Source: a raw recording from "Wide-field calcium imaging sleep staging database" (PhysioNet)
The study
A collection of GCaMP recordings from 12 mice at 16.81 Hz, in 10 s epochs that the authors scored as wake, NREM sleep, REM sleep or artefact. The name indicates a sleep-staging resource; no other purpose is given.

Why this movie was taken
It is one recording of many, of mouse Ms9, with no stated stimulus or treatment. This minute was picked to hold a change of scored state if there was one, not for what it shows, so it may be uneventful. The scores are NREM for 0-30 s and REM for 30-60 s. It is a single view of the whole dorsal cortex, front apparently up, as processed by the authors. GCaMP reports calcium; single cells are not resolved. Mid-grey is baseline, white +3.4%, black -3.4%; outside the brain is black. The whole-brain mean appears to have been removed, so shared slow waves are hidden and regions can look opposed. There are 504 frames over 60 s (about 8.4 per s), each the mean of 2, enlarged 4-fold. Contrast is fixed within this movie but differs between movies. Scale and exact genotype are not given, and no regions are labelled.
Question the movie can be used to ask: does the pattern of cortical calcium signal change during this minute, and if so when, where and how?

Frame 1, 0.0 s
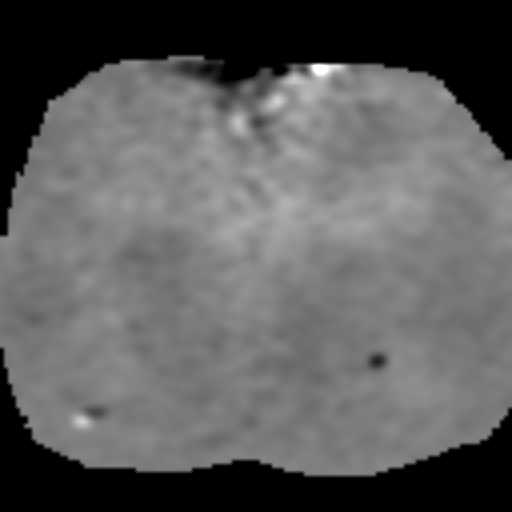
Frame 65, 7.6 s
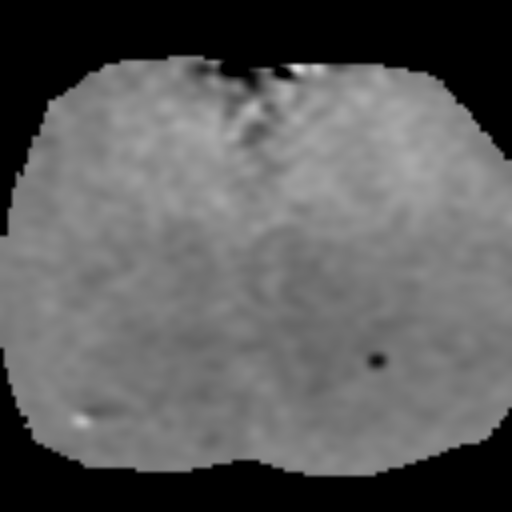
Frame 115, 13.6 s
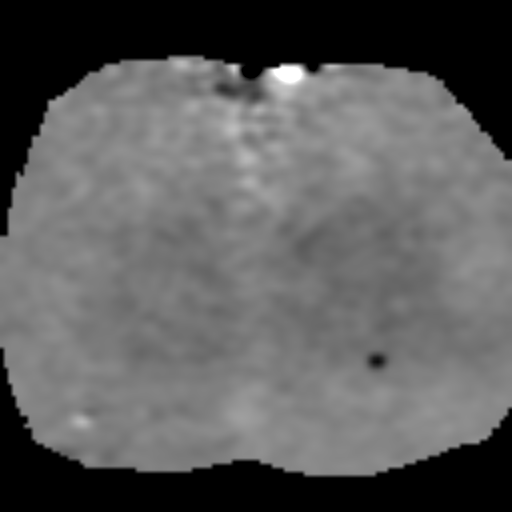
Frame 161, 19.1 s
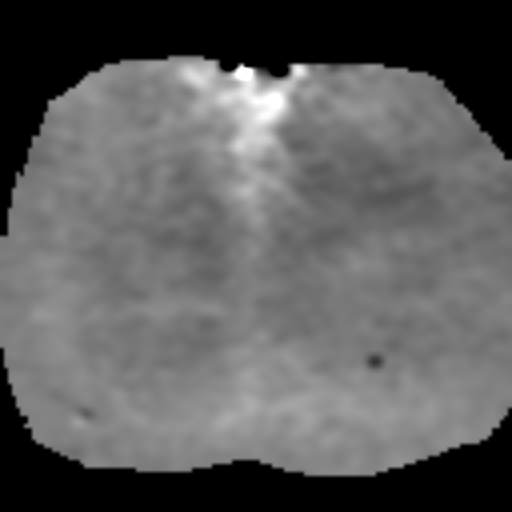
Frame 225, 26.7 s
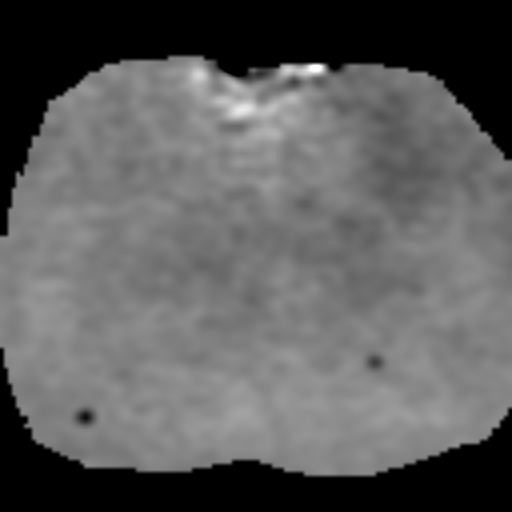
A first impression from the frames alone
The REM-like regional balance is assembled in steps during scored NREM: repeated central dips, then a dip that does not recover, then frontal loss. Seen: paired central areas dip below the brain-wide mean near 12, 15.5 and 19.5 s, recovering after the first two but not fully after the third. Posterior cortex climbs meanwhile, and frontal cortex falls at about 21-22.5 s. Known: a posterior-high, sensorimotor-low pattern becomes more frequent over the 20 s before REM in other mice. Inference: at single-transition level the change may be a flickering approach, with failed excursions into the REM pattern before it locks, rather than a smooth ramp. With mean removal this could instead be slow NREM fluctuation that happened to precede REM.

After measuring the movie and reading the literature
REM-like cortex pattern builds up, fluctuating, before REM
In two of two recordings of one mouse, but not clearly in two other mice, the cortical map drifted towards its REM pattern before REM was scored, with brief swings on top that also occur in non-REM sleep not leading to REM; a stepwise assembly was not shown.

What could not be tested comes first: no EEG or EMG, no signal before mean removal, no blood-volume record and only four NREM-to-REM transitions. Whether the swings belong to the transition is therefore open, and the tests possible here mostly went against a stepped assembly.

The dips the first reader saw are real. Paired central areas, probably somatosensory by position, fell below the brain-wide mean near 12, 15.5 and 19.5 s, both hemispheres together (r = 0.95) and well above noise. Posterior cortex climbed by about 0.55% and stayed up. But the third dip did recover, by 22-23 s, and frontal loss was not a clean last step: on the right it began with the third dip, on the left it was temporary.

Projected on the early-REM map, the cortex moves towards REM from 10 to 26 s with two reversals; the map from another recording of the same mouse gives the same trace. Only the third dip is properly REM-like. A straight line fits the half-minute better than one or two steps. From 24 s the pattern is already REM-like, so with 10 s scoring the true onset may be earlier than 30 s.

Counts limit the claim. A gradual rise is present in 2 of 4 transitions, both from Ms9; Ms2 shows a small step near 19 s and Ms1 no rise. Two of two Ms9 control segments rise less, but one nearly matches Ms9_fc8. Swings occur in both controls at similar rates, and the number counted here runs from 7 to 1 with smoothing.

Some measurements favour real flicker. Ramp surrogates from one control match the count in only 3-5% of runs (18-26% from the other; 0% from the quiet first 10 s). Central fluctuations are larger before both Ms9 transitions, and posterior-minus-central swings number 5 in 60 s against 2 in 50 s, too few to decide, the control swings being at least as large.

Processing could have shaped this. Mean removal hides whether the centre falls or the rest rises. Central dips mirror the anterior midline in all four Ms9 movies and a posterior spot drifts from about 17 s, so blood volume may contribute. Frame averaging and clipping cannot make the swings.

The nearest paper opened, PMC9653484, already reports transient REM-like events in NREM and their linear increase in the 20 s before REM. What remains is one mouse's example, best read as a fluctuating rise.

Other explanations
1. Real flicker with failed excursions, about 15%. For: enlarged central swings and reversals in 2 of 2 Ms9 transitions; 0 of 2 controls reach the half-REM level (0.235) in NREM. Against: at that level there is one reversal in Ms9_fc5 (up 18.4, down 20.6, up 21.9 s) and none in Ms9_fc8 (single crossing at 27.6 s); a noisy ramp gives the same; Ms2 has one excursion and Ms1 no such approach.
2. Blood volume, vessel or optical signal, about 15% as main cause, plausible in part. For: central dips mirror the anterior midline (r = -0.72 at 10-24 s), as in all 4 Ms9 movies (-0.57 to -0.70); the left posterior spot slides from +0.6 to -2 between 17 and 42 s and also falls in Ms9_fc8; arterioles dilate slowly over tens of seconds in REM (PMC7758068). This could produce the slow rise. Against: the 3-4 s dips do not follow the spots closely (r = -0.16, -0.32). Correction used: unknown.
3. REM began earlier than scored (10 s epochs). The pattern is >=0.92 REM-like from 24 s. Compatible with the best explanation, but weakens 'during NREM' after about 20 s.
4. Mean removal creates the opposition, about 5% as sole cause. It may turn 'rest rises' into 'centre dips'. Posterior-minus-central swings survive if the mean was simply subtracted; if it was regressed out they might not.
5. Independent slow NREM drift that happened to precede REM, about 5%: the Ms9_fc6 slope (0.071) is close to that of Ms9_fc8 (0.086).
Sensor noise and clipping excluded: noise, fewer than 1 in 10,000 values saturated.

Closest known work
Nearest: PMC9653484 (opened, passages; figures not seen). Same: cortex-wide mouse calcium imaging with global signal removed; REM-like pattern (medial/occipital high, sensorimotor low); NREM switches transiently between REM-like and opponent events (Fig. 5c by caption; 1:1.1); REM-like occurrence rises linearly over the 20 s before REM (Fig. 6a caption, 15 recordings, 5 mice). Differs: averaged; in the passages read there is no count of reversals per transition and no regional order. Left as new: only a single-mouse description of reversals before two transitions, whose special status is not shown.
PMC13270127 (opened, passages): a brainstem infraslow component rises before NREM-to-REM and gates stimulation success; other region, slower.
PMC7758068 (opened, passages): large blood-volume and arteriole changes in NREM and REM; a confound.
PMC13474266 (not opened; abstract): vigilance transitions as continuous processes, EEG/EMG.
PMC5298853 (not opened; abstract): 0.02 Hz NREM fluctuation, about ten times slower than these swings.

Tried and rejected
Noise (0.07-0.09 against swings of 0.3-0.5, left-right r 0.95). Circularity for Ms9 (the other recording's map gives the same trace). Anterior midline and spots as drivers of the projection (masked). Clipping. Frame averaging: each frame averages 2 raw samples (about 0.12 s), too short to make 3-4 s swings; but the count of reversals depends on my smoothing, 7 to 1. 'Third dip locks' (full rebound). Lasting bilateral frontal loss (left recovers). Fixed order (not repeated: in Ms9_fc8 the centre falls from 8 s, posterior rises from about 22 s, left frontal does not fall). Limits: Ms2 and Ms1 projections use their own late-REM map and are partly circular, and early- and late-REM maps give different traces. The map does not mark REM throughout: in Ms9_fc8 it is lost by 39 s although REM is scored to 60 s, and it appears at 33 s in scored wake in Ms9_fc1.

